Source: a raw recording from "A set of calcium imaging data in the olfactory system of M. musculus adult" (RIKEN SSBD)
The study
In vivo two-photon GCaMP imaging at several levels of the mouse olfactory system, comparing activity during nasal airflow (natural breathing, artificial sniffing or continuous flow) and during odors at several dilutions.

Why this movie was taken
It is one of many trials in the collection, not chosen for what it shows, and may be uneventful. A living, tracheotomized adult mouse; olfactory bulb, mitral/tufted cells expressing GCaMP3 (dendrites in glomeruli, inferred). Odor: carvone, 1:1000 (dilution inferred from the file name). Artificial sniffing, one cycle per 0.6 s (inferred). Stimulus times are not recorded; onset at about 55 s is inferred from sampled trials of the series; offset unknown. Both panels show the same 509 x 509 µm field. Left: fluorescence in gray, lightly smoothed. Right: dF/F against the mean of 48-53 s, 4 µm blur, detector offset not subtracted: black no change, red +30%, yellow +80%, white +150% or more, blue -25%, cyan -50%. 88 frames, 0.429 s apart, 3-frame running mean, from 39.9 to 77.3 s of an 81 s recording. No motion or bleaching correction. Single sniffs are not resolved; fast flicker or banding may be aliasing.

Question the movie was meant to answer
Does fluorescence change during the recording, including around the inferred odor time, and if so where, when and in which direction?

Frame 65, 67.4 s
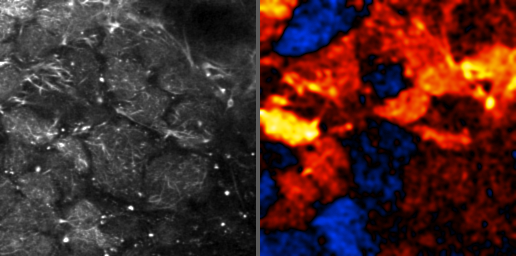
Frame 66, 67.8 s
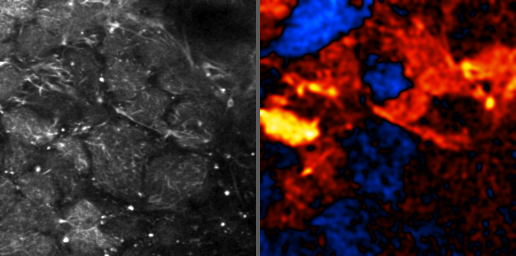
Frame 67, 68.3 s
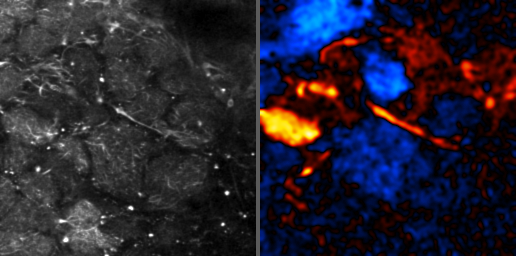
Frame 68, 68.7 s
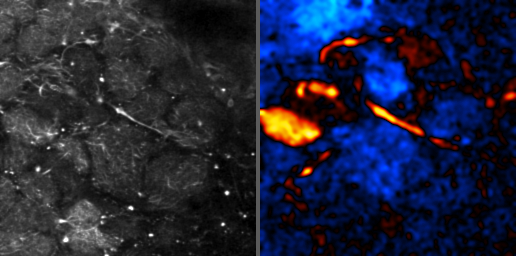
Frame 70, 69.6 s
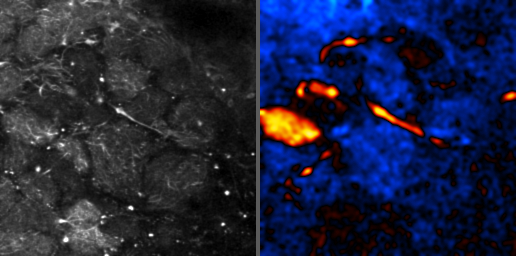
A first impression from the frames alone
At least four thin processes stand out together as carvone excitation collapses, then fade over seconds. Seen: between 67.8 and 68.7 s several separate processes rise while the glomeruli around them fall to or below baseline. The border process becomes plainly visible in the raw image. It fades unevenly: the thicker end near the glomerulus above the central one lasts longest, and the far end looks forked at 73.9 s. Established: some neurons around glomeruli respond at odor offset (PMC3578271). Inference: these may be dendrites of a small class of offset-active external or superficial tufted cells whose processes run between glomeruli, with the trunk or soma near the longer-lasting end. The hooked and oblique members show that this is a field-wide set rather than two isolated dendrites. Some may have been active earlier and masked by bright neighbours, and an odor-locked axial shift is not fully excluded.

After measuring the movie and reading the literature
A few nerve processes brighten as odor ends
In one living mouse, four thin nerve-cell processes between the round units of the smell center brightened for a few seconds just as the response to carvone collapsed, and did so in all three trials examined, though which cells they are and why they do it is untested.

What cannot be tested comes first. There is no stimulus record, blank, second odor, varied duration, structural channel or cell fill. Cause, odor-end locking and cell type therefore remain open.

What is seen is clear. When the carvone response collapses, four thin processes between glomeruli brighten: one on the border between two central glomeruli, one curve, one hook and one oblique segment. All four do so in three of three trials, in one field of one animal. Regions drawn on trial 8 give border rises of 81, 59 and 37% above the late-odor level in trials 7, 8 and 9, curve 66, 39 and 24%, hook body 32, 29 and 29%, and oblique 25, 27 and 23%. Moving each region to 1000 other places reproduces a rise above both baseline and late odor at most twice per trial. The rises fall within about one to three frames of the field-wide collapse and half-decay in 1.7-3.4 s.

Several results limit this. The hook region as a whole hardly changes; only its limb and thick body rise. The oblique process misses the automatic size cut in trial 9, and its upper part and beads merely persist. Against late odor alone, other places can match curve, hook and oblique, because suppressed areas recover. Whether the border process was silent or suppressed during odor depends on the background chosen, so I withdraw a firm split into offset-only and ON-plus-offset cells.

Movement is the main rival. There is no lateral step at offset, and stable puncta average 95-97% of baseline contrast, though individually 56-116%. A small axial shift explains doubling poorly but is not excluded. Three-frame averaging blurs timing and cannot make a rise lasting seconds; gamma and unknown detector offset make percentages approximate.

I read this as offset calcium activity in a few labelled neurons, about 80% likely. Firing and release from inhibition are inferred. The reader's external tufted cells are disfavoured: no off-responses in almost 1000 pairs, but occasional ones in mitral cells.

The nearest known result is PMC3578271: juxtaglomerular neurons responding at odor offset, 3% of responders, with latency following duration. What is left is a modest new case: processes under inferred mitral/tufted labelling after a longer odor. Two of the four weaken from file 7 to 9 while the field response does not, but three trials of assumed order cannot carry that far. The source paper was not found.

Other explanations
1. Odor-locked axial shift (about 12%). For: a small lateral shift exists during odor; puncta are not uniform at offset (0.56-1.16, SD 0.11-0.12, mean slightly down), so some local change is possible. Against: no lateral step at offset, no punctum gains more than 16%, different sizes and time courses in different objects. Not excluded without a structural channel.
2. Unmasking only (about 3% for the four). Against: raw brightness rises. It does fit the upper oblique segment and beads.
3. Continuing ON response. Hook limb, hook body and oblique were already bright in odor, so they are ON plus a further rise; the whole hook ROI is mostly persistence.
4. External tufted cells in particular (about 15-20%). For: position. Against: no off-responses in almost 1000 external tufted cell-odor pairs (PMC4219419). Other superficial tufted cells, obliquely cut mitral/tufted dendrites or stray juxtaglomerular expression are open.
5. Valve or airflow change at odor end, or falling concentration passing through an effective range. Not testable without a blank.

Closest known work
Nearest: PMC3578271 (passages opened). Same: sparse juxtaglomerular neurons with calcium increases at odor offset, latency following odor duration; 3% of responding cells and 2% of responding glomerular regions. Differs: bulk-loaded dye and cell bodies, pulses typically 2 s. Left as new: only that the signal is seen in processes between glomeruli under inferred mitral/tufted labelling after a longer odor (about 12-13 s, inferred), repeating in 3 trials.
PMC4219419 (passages opened): mitral cells occasionally show off-responses, glomerular interneurons rarely, none in almost 1000 external tufted pairs; against the reader's favoured class.
PMC6620393 (passages opened): rebound after hyperpolarization in external tufted and vasopressin cells in slices; possible mechanism only.
PMC6597857, PMC8059884 (passages opened): diverse mitral/tufted dynamics and glutamate drive; returned passages showed no offset-excited processes.
PMC5719977 (search listing only): mitral adaptation to continuous odor; not opened.

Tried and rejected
Ring-subtracted timing was dropped because a falling ring makes an apparent rise; raw frames were used. Half-rise interpolation failed where there was no rise and was replaced in a check. A null scored only against late odor proved too permissive, because recovering suppressed areas pass it, so baseline was added. Drifting bright points (labels 33, 35, 36) were not counted. The perpendicular-profile test of suppression in border was inconclusive. The offset-only versus ON-plus-offset split of the first report is withdrawn as a firm claim.
Could processing produce it? Averaging (3-frame running mean) blurs timing by about a frame but cannot create a rise lasting seconds. The dF/F display and its uncorrected offset were not used; measurements come from the 8-bit gray panel with gamma inverted, so percentages are relative to an unknown offset and approximate. About 0.1% of pixels saturate; no identical consecutive frames. The excerpt ends at 77.3 s, before the right-edge object recovers. Lack of motion correction leaves axial movement open.

